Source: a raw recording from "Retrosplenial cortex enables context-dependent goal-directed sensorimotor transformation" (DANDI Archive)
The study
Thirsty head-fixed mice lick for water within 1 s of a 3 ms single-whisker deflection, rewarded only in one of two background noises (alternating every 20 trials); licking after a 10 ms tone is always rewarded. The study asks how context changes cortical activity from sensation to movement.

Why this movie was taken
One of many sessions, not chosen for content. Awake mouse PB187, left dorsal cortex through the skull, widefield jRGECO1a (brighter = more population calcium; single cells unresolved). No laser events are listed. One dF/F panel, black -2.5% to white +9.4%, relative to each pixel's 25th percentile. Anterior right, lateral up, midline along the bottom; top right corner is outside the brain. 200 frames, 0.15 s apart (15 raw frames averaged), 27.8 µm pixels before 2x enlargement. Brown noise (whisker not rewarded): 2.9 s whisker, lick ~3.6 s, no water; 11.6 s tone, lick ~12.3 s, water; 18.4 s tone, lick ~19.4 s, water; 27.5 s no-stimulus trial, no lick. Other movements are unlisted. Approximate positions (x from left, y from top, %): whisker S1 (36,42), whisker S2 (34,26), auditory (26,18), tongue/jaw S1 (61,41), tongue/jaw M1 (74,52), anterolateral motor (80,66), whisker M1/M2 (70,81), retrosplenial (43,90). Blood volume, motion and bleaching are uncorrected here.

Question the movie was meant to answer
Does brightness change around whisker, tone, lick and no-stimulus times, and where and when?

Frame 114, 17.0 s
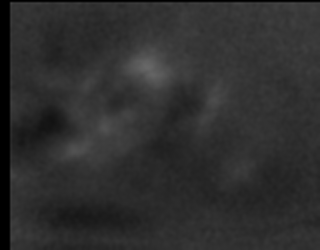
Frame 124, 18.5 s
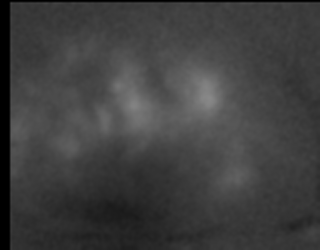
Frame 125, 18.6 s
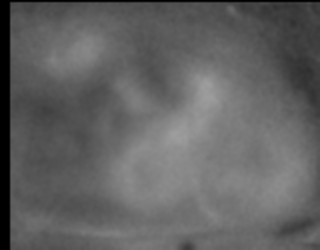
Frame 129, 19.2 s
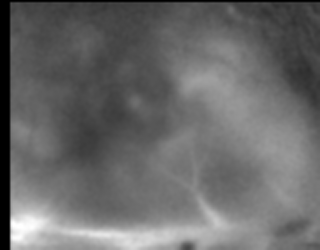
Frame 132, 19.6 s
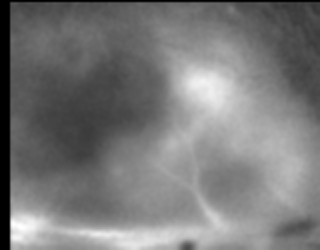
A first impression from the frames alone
The S1–motor pair that bursts together in quiet matches the two islands left dim during licking. Seen: at 17.9 s (frame 120) a compact lateral S1 patch and a compact motor patch are bright together over a dark background. Close to the same two places stay dim while surrounding cortex is active around licks: the motor island at 3.9–4.2, 12.8–13.5 and 19.2–20.6 s, and the S1 island as a notch at the first broad spread (3.1–3.3, 11.8, 18.6 s), then within a wider dark region. The notes describe the quiet bursts and the dimming separately and never join them. Inference: one linked S1–M1 whisker or nose subnetwork may fire spontaneously in quiet and be bypassed or suppressed while the orofacial network licks. Background: S1 and M1 are reciprocally connected, and whisker and tongue motor areas are known to act differently in lick tasks. Uncorrected blood, or a nearby vessel, could also make the dim motor disc.

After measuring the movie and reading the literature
Touch–motor patch pair coupled at rest, dimmer during licking
In both movies with licks from one mouse, a touch patch and a motor patch of cortex that tend to brighten together between licks brightened less than their surroundings around all six licks; a second mouse showed this weakly and a third did not, and the cause is untested.

What could not be tested comes first. There is no blood correction, whisker video or body-part mapping, and the calcium-insensitive control is one mouse with one lick. So cause and identity are inference. One test also went against lick-specificity: in the main movie the motor patch falls behind its surroundings as global brightness rises in quiet as much as around licks (slopes -0.23 and -0.21).

The observation itself holds. Masks drawn only from the quiet burst (frames 118-121) were relatively dim, both together, around 6 of 6 licks in two movies of mouse PB187, below every quiet window of equal length. Random pairs at the same distance were as dim in 0.4% and 0.0% of cases. The motor match is the better one (Dice 0.57-0.63 in lick windows); S1 matches very well at the first spread (0.83) but otherwise overlaps only part of a wider or displaced dim zone, and on 3 of 6 licks is not unusual against random places. PB174 shows the effect on 2 of 2 licks but weakly. PB176 shows it on 0 of 2.

The pairing is stable in PB187: resting correlations of 0.66, 0.71 and 0.65 in three movies, surviving removal of the burst and regression of other regions, but weakened by global-signal regression. Other quiet hot spots are not generally dim around licks, although one medial patch from the same burst is.

"Suppressed" is too strong. Both places generally brighten, only less than neighbours, and stay positively correlated in lick epochs (0.73, 0.86).

Could processing create it? Averaging 15 raw frames removes lick-by-lick timing but cannot make two distant sites covary. The per-pixel 25th-percentile subtraction is constant in time, and the contrasts in checks are changes from baseline, so it cancels. Local filtering does create troughs beside bright zones, but unfiltered patch-against-ring traces mostly agree. Thirty-second excerpts limit the number of licks. Uncorrected blood may deepen the later disc.

The likeliest reading is ordinary somatotopy. Barrel–motor islands of resting co-activation are published (PMC4909937), barrel neurons tag the same two regions, and the source paper maps spontaneous correlations that include wS1 and wM1/2. From the laboratory's published coordinates I infer the motor patch is near whisker M1; the S1 patch, between the C2 whisker and tongue/jaw sites, may be snout, nose or lip. What remains new is narrow: in one mouse clearly and a second weakly, the resting pair falls in relative troughs of the lick map.

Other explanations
1) Active suppression or bypass during licking (about 12%). For: S1 is 0.0% above its pre-stimulus level 0.6 s after the 18.4 s tone while its ring is +1.4%; in the other PB187 movie both patches fall slightly below it after the 18.9 s whisker trial (S1 to -0.8, ring -0.2). Against: the motor patch rises 2-5.6% at first, S1 rises on most licks, and the 18.4 s baseline directly follows the burst. Needed test: blood-corrected data with whisker video; cannot be run here.
2) Blood volume or a nearby vessel as sole cause (about 12%). For: no correction; vessels brighten around licks and the motor disc lies between branches. Against: early onset, fast positive quiet bursts at the same pixels, no focal pair in tdTomato. The control is weak: one other mouse, one unrewarded lick.
3) Processing (about 6%): spatial filtering makes troughs beside bright zones, and the limb patch lies between the two. Against: partial r 0.72/0.77/0.52 and ring-subtracted 0.67/0.74/0.69 in PB187; unfiltered patches also rise less than rings in most samples.
4) General low gain of the two places in any widespread activation (about 25%, overlaps the best explanation). For: main-movie motor slope. Against: S1 quiet slope is near zero (-0.05, 0.04) in both movies, motor quiet slope +0.08 in the second.
5) Another body part (nose, lip, forelimb): open, and compatible with the best explanation. In PB176 the best partners were (180,80) and (252,145), and both were bright around licks. That search also picks pairs in PB187's second movie and PB174 that are not dim, so it is not evidence for the label.

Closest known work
Nearest: PMC4909937 (opened, passages; Murphy 2016): barrel seeds correlate with motor areas in head-fixed mice, with 'islands of remote co-activation' in motor cortex for barrel and hindlimb seeds; drinking activates sensory and motor cortex. Same: the resting S1–motor island pair. Left as new: the resting pair coincides with relative troughs around licks.
PMC13313688 (opened, passages): same dataset; spontaneous seed correlations link whisker sensory areas and wM1/2. Differs: no lick-time comparison found.
PMC5328594 (opened, passages; Xiao 2017): spikes of barrel neurons tag barrel and motor cortex, matching projections; no clear map in GFP mice.
PMC5196025 (opened, passages; Sreenivasan 2016): wM1 defined by wS1 axons; silencing wS1 lowers wM1 firing and whisking.
PMC6859494 (opened, passages; Mayrhofer 2019): distinct wM1 and tjM1; silencing wM1 left lick hit rate unchanged.
PMC8285666 (opened, passages; Esmaeili 2021): whisker stimulus transiently reduces orofacial tjM1/tjS1 activity, the opposite areas and another epoch.
PMC6608481 (Vanni & Murphy 2014, reciprocal somatomotor connections): could not be opened; seen only in a reference list.

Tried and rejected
Chance overlap: rejected for the pair in PB187 by same-distance random pairs (0.4%, 0.0%) and quiet pseudo-lick windows; single-patch S1 placement is not significant on 3 of 6 licks. 'Any quiet hot spot is dim around licks': rejected (175 and 181 other hot-spot detections, only 38% and 45% negative), though the medial patch of the same burst is also dim in the main movie. Coupling driven only by the 17.9 s burst: rejected (r=0.58 without it). Coupling made by the filter: not supported, but global-signal regression weakens it (0.44, 0.14, 0.20). Motion, clipping, repeats: negligible. Absolute darkening: not found overall. Lick-specificity of the motor dimness: not shown in the main movie. Circular-shift p values in a check are optimistic because quiet epochs were joined, and quiet windows in a check overlap. Cross-mouse registration failed, so other mice were compared at caption-frame coordinates. Free seed search was not used as proof. One script failed and was rerun. Not runnable here: blood correction, whisker video, body mapping, more mice, single-lick timing.

